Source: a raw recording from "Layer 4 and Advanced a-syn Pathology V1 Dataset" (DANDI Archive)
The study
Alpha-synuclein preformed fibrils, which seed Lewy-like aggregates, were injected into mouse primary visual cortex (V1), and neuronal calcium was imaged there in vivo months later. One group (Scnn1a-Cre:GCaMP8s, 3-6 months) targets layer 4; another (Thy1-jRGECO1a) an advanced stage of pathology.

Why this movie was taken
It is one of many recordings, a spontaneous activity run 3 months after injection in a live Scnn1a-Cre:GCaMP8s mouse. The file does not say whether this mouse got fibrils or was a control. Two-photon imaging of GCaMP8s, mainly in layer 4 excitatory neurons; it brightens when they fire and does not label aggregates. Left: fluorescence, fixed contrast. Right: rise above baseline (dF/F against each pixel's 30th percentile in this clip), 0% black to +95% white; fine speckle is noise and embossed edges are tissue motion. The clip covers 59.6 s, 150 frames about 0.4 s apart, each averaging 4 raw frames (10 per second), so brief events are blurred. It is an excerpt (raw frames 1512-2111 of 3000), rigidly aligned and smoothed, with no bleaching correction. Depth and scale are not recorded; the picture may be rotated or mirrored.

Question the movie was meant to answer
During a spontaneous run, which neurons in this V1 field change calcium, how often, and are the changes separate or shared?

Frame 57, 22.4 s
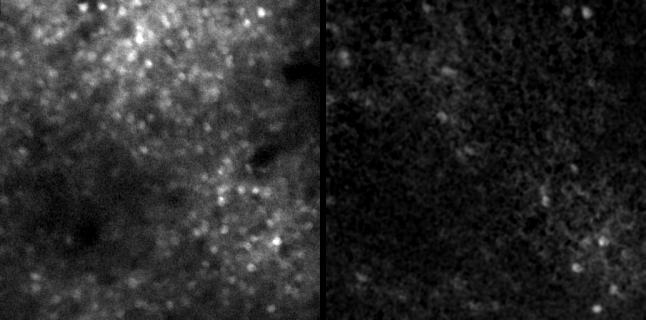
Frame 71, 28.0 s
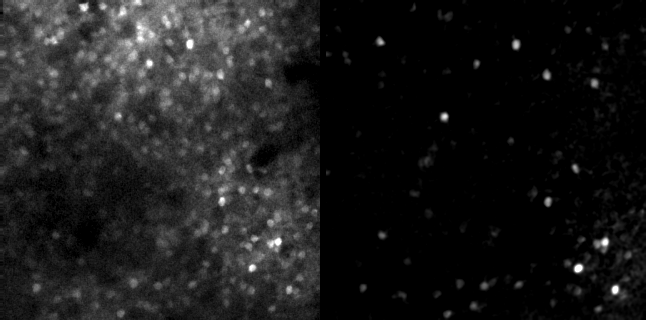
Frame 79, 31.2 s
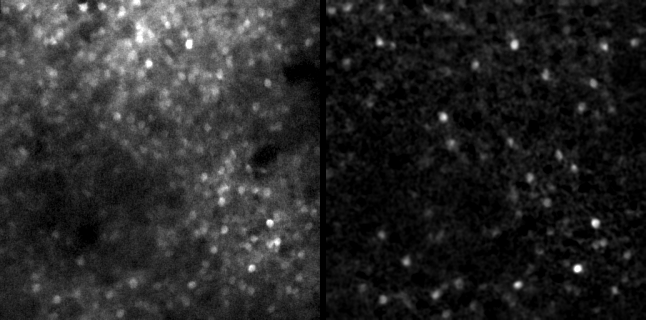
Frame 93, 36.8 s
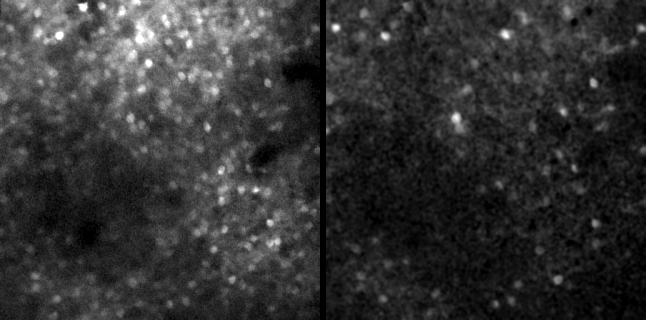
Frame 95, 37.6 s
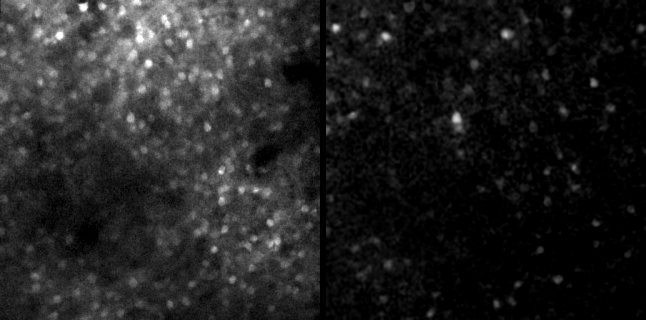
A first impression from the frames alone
The field returns to the same set of in-focus cells twice, as if the tissue moves between preferred depths. Seen: one set of cells (the upper and outer dense-patch somata, the elongated cell beside the vessel, several on the vessel side of the bright region) appears around 23-32 s. It fades, then returns together at about 44.4-47 s. A soma near the field edge beyond the patch, bright in the first 17 s, is lost and returns only at about 40-42 s, when the earlier set is back. From about 50 s the pattern settles into a third arrangement. The notes record similar numbers of dimmed and brightened spots across the first change, as expected when one layer of cells replaces another. Inference: the tissue moves in depth, mostly elastically, between repeatable positions. Posture, running or licking, or slow vessel dilation swelling the tissue, could cause this. If movement and arousal are linked, real firing changes may coincide with the shifts and be hidden by them.

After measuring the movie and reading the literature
The same neurons brighten together twice
In one minute of spontaneous activity in mouse visual cortex, one set of cells brightens together twice while another set dims; most of these cells stay visible in the same places throughout, so changing activity fits better than one layer of cells replacing another, though a small focus shift cannot be excluded.

The reader saw a set of cells appear at about 23-32 s, fade, and return together at 44-47 s, and inferred that the tissue moves between preferred depths. The tests that would settle this need a structural channel, a z-stack or a running record, and none exists in these files.

The recurrence is real but partial. The field is stable for 22 s, switches near 22.4 s, drifts from 33 s, partly returns at 44.4-47 s and differs after 50 s. Of 324 cells, 52 brightened and 47 dimmed at the first switch; 62% of the gainers rose again and 51% of the losers fell again, against base rates of 14% and 17%. The rest did not repeat. Matching frames on the left half of the field predicts the right half at r 0.54 at best. The edge soma returns from about 34 s in sudden steps, in a pattern that is not clearly the first one.

Replacement of one layer of cells by another is not supported. 41 of 57 gainers were already distinct cells before the switch, and 55 of 62 losers remained so after it, against 51 of 2148 off-cell points. Soma width is unchanged, and texture away from active cells correlates at 0.965-0.99 between epochs. Gainers rise fast and fall slowly (51 of 57), while only 19 of 62 losers show the reverse that a mirrored depth trace would need. I infer, without a direct test, that most of the change is firing in a shared slow state with on and off groups.

Several measurements go against this. The groups mirror each other on average. Non-soma texture follows the cells and recurs slightly more than in a synthetic movie where only somata change. 16 of 57 gainers were not detectable before the switch, and losers show no more calcium-like kinetics than stable cells. A shift of a few micrometres, smaller than a soma, would pass most of these tests. I put activity at about 58%, small depth shift at 28%, a mix at 12%. 'Preferred' depths rest on one partial return with drift in between.

Frame averaging, alignment and the display baseline cannot create the return; the excerpt limits any claim about how often it happens. Among five other movies, one run of the same mouse has similar long states. Recurring V1 ensembles, on/off groups and z-motion artefacts are all published, so nothing new is shown. The claim covers these cells in this minute only; the cause, and any link to arousal or to alpha-synuclein, is untested.

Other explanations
(a) Small depth shift as main cause, about 28%. For: mirrored groups; 47 of 324 cells dim as 52 brighten; halves of the field share the trajectory (canonical correlations 0.99, 0.98, 0.89; shuffled mean 0.96, 0.78, 0.31, a check, so the first says nothing); texture recurrence; 16 of 57 gainers undetected before. Against: points 1-4, and the poor cross-half match at the return, which a purely rigid return to one depth should not give, unless activity or tilt differs. (b) Mix of arousal-linked firing and slight movement, about 12%. (c) 'Preferred' depths: n = 1 partial return with continuous drift between; any smooth path could do this. (d) Lateral motion: residual shifts mostly below 1 px; under 2%. (e) Splice or repeated frames: none. (f) Vessel dilation as driver: dark-vessel areas show no step at 22 s and no return at 44 s, only a late decline; crude.

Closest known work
Nearest for the pattern: PMC11015011 (opened in passages): V1 ensembles with activated and inactivated cells; calcium decays of about 5.8 s in spontaneous activity. Same: paired on and off groups, slow decays. Differs: its on/off groups are tied to grating stimuli.
PMC8376248 (opened in passages): recurring spontaneous ensembles in layer 2/3 of awake mouse V1, some neurons positively and some negatively correlated with running. Same: co-active sets recur without stimulus. Differs: layer 2/3, over days.
Nearest for the reader's inference: PMC7318612 (opened in passages; Ryan 2020): z-motion of several microns in awake mouse V1 makes some boutons brighten and others dim during running. Same: mirrored gains and losses. Differs: boutons, with a vessel channel to measure z and running recorded.
PMC5030095 (not opened; abstract): locomotion and layers 2/3 and 4 of V1. PMC8643497 (not opened; abstract): cortical activity after striatal alpha-synuclein seeding.
Left as new: nothing demonstrated; only the layer-4 label and the 5-10 s duration differ, in one movie.

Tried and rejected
First texture test seemed to prove depth change, but its background subtraction let soma changes leak into 'dark' pixels; with masked filtering and a synthetic soma-only movie the recurrence shrank from +0.075 to +0.03. Dark-hole test: the synthetic movie gave nearly the same result, so it cannot discriminate. Onset spread (10-90%: 22.4-28.4 s gainers, 20.8-25.2 s losers) was first counted for activity; dropped, because the motion-rich rec_16238941 has similar spread (IQR 0.8-1.5 s against 0.8-1.6 s here) and slow depth drift would also scatter onsets. First visibility measure, median local contrast (0.39 before the switch; random points 95th percentile 0.45), was too weak and was replaced by the peak count in a check. Registering other movies of the same mouse as a depth reference failed.
Processing: averaging of 4 frames blurs events under 0.4 s but cannot create a 10 s state or a return. Rigid alignment cannot remove depth change. The 30th-percentile baseline affects only the right panel; measurements used the left. No bleaching correction, but bleaching cannot give a return. The excerpt (600 of 3000 raw frames) limits how often the pattern can be said to recur.

